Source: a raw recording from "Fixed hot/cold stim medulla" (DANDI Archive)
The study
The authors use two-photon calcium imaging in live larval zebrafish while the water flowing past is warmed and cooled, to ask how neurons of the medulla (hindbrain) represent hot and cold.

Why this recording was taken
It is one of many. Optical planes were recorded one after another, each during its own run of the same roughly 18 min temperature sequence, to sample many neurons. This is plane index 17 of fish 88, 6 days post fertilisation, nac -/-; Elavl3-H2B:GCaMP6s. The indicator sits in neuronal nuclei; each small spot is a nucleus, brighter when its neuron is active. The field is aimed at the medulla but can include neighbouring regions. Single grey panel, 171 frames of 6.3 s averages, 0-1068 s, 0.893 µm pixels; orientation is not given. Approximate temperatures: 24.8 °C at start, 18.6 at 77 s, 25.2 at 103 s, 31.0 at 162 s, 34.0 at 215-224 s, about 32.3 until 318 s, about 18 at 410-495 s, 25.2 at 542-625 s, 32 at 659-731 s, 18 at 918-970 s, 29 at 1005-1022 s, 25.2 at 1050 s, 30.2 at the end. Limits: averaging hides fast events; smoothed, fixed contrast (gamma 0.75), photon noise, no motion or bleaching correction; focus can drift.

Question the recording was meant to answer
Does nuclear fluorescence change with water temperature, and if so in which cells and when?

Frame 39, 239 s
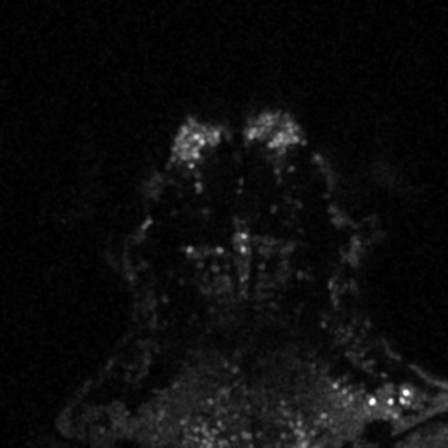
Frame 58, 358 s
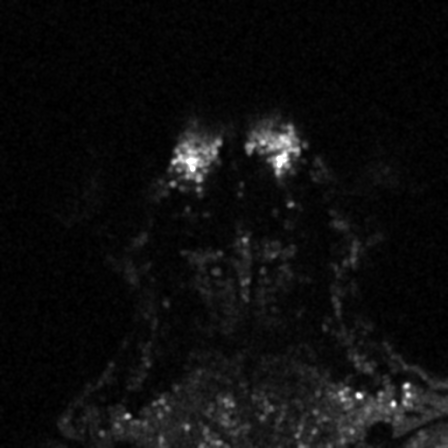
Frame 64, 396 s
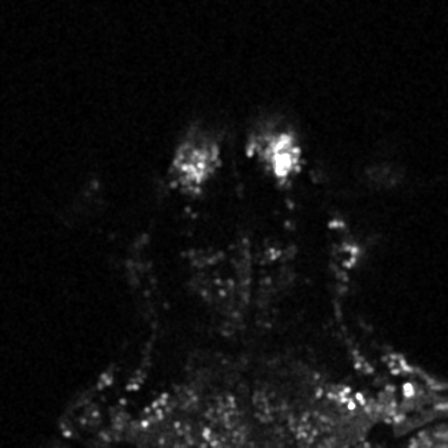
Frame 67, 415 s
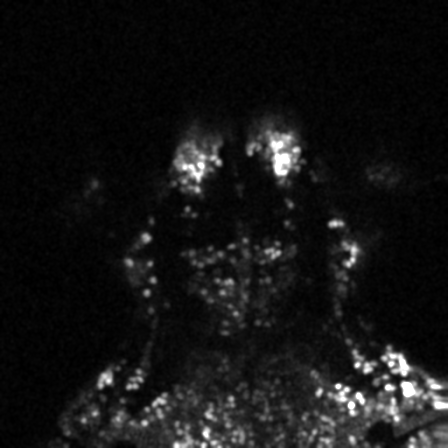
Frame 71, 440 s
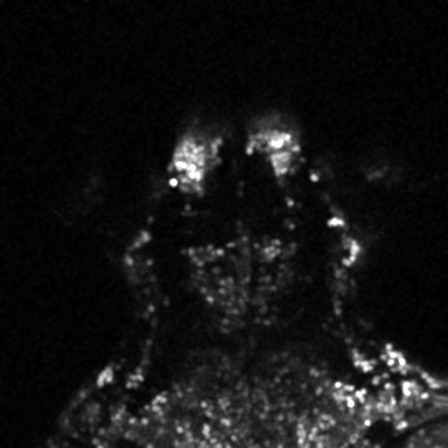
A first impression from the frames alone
Sparse nuclei stand out in both groups during each warming phase. Seen: at 151 s (first warming), 214 s, 666 s, 999-1005 s and 1068 s, a few isolated nuclei in one or both groups are bright against dimmer neighbours. On warm or neutral holds (182, 609, 697-710 s) the groups look much more even. The 151 s set appears between 119 and 182 s in a broadly similar layout, although the patch cluster is silent then. In the cold the groups instead brighten densely. Inference: a minority of warming-driven neurons may be intermixed with the cold-associated majority, hidden because the group mean falls with heat. Notes 5 and 13 treated these cells as hard to read. The tissue slides during warming, so newly focused bright nuclei are the main rival.

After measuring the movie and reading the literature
A few nuclei brighten while warm water gets warmer
In one larval zebrafish, about eight of 70 spots measured in two paired, bright groups of brain cells brightened briefly in three clear warmings from 24-29 °C to 31-34 °C and more weakly in two others, but not when the water stayed hot or cooled, nor in one warming from about 20 to 24 °C, and tissue drift is unlikely to explain it.

The first reader saw isolated nuclei stand out in two paired bright groups during warming, and feared that tissue sliding might explain it. Tissue does slide and change depth. I therefore used tissue outside the groups as a depth index and compared warming frames with hot-hold or cooling frames that looked equally deep.

Two results limit the claim. Not every warming works: of seven, three are clear, two weaker, one weak and one absent. And no tail movement was recorded, so heat-evoked movement cannot be separated from temperature sensing.

Within those limits the sparse pattern is real. Maps from the three clear warmings agree at 0.79-0.87, and at 0.75-0.85 with depth gradients removed. A template that excludes the tested warming reaches 0.80-0.86 there and about 0.6 in the two weaker ones; controls reach at most 0.54. The fairest size comes from choosing eight of 70 nuclei in other warmings and measuring the held-out one. All eight rise in five of five warmings that reach 29 °C or more. Median increases are 1.0-1.5-fold over matched frames in the clear three, 0.33 and 0.66 in the others. They divide four and four between sides. The remaining nuclei do not rise as a population, although 6-11 of them exceed 0.3, so the set has no sharp edge.

The missing response is informative. As water warmed from about 20 to 24 °C at 521-534 s, the tissue had slid by a similar distance and lay at similar depth, yet only two of eight rose. Compared directly with those frames, the eight were 4-6 times brighter in the clear warmings while the rest were unchanged. This argues against focus as the cause. It also hints at a warm-range requirement, but this is one ramp following a cold period, and the earlier cool-range warming gave a weak response near 25 °C. Control frames moved more slowly than warming frames, so residual tilt is not fully excluded.

The activity is brief: it declines around the end of each clear ramp, and is low on the hot hold and on cooling through 30 °C, with isolated template values up to 0.54 on the hold. The listed 666 s frame is only a partial match.

Other planes and another fish show sparse warming-related patterns, but not in these groups and without the warm-range restriction. The record gives only the aim, and no source paper was found. The nearest paper opened concerns visual responses in the inferior olive, a possible but unverified identity. Heat-responsive hindbrain cells are, from memory, known, so I score this a new case of a known kind in one fish and plane.

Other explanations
1. Focus/slide bringing bright nuclei into view (0.08). For: tissue moves in each warming; warming frames slide 0.5-2.1 px/frame against 0.2 in controls, so controls are not speed-matched; depth index is one-dimensional and residual tilt is possible. Against: outside-tissue and group-internal matching, depth-gradient removal, direct comparison with W4 at similar slide and depth.
2. Heat-evoked movement or arousal (0.40 as cause of real activity). For: focus jump at 220 s. Against, weakly: template is lower there than mid-ramp. Test needed, tail tracking, cannot be run.
3. Steady warm tuning (0.04). Against: low on 32 °C hold, at 29.1 °C (1011 s, 0.08) and while cooling through 30 °C. For: 0.54 at 704 s and 0.49 at 723 s on the hold.
4. Temperature dependence of GCaMP (0.02): would change all spots; the median of the rest falls.
5. Unmasking as neighbours dim (0.02): brightness itself rises above matched warm frames.
6. Flow or valve artefact (0.03): absent in W4; flow was not recorded.

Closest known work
Nearest opened: PMC10883660 (passages read), two-photon imaging of the larval zebrafish inferior olive with visual motion. Same: method and possibly structure (identity of our groups is a guess). Differs: no thermal stimulus in the passages read. Left as new: brief warming-related activity of a sparse subset in these two groups. PMC13541626 (opened for thermal words): whole-brain voltage imaging, no thermal stimulus found in the passages. Not opened, abstracts only: PMC11255392 (flash responses in inferior olive), PMC8197303 (heat-stress calcium signals, ubiquitous GCaMP6s), PMC8687733 (rat spinal hot/cold responses). Recalled lead, not a test: Haesemeyer et al. 2018, heat-responsive ON/OFF hindbrain cells; the id I recalled, PMC6078794, was not in the collection.

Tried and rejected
Raw comparison without depth matching: confounded by slide. Absolute depth reference: unavailable (same-fish planes offered are 3, 4, 7). Treating 220 s and 666 s as warming responses: rejected. Quoting sizes of nuclei picked on the same data: replaced by held-out sizes. W1 before 101 s and W6 at 993 s could not be depth-matched. The 3 SD rule is reported although it understates W6 (one spot) and misses a variable nucleus at y126 x198 (1.77, 1.90, 1.56, 1.23, 0.15 in W2, W3, W5, W6, W7). A slide-speed-matched control pool could not be built: only four control frames move >0.4 px/frame (their template r -0.43, -0.07, 0.16, -0.01). Raw-data processing: 15-frame averaging, 1.3 px smoothing and fixed contrast cannot make chosen nuclei recur selectively; averaging with slide could blur spots and hides fast events. Saturation covers 10-41 group pixels in five warming frames vs 2 in one control, so peaks are if anything underestimated.

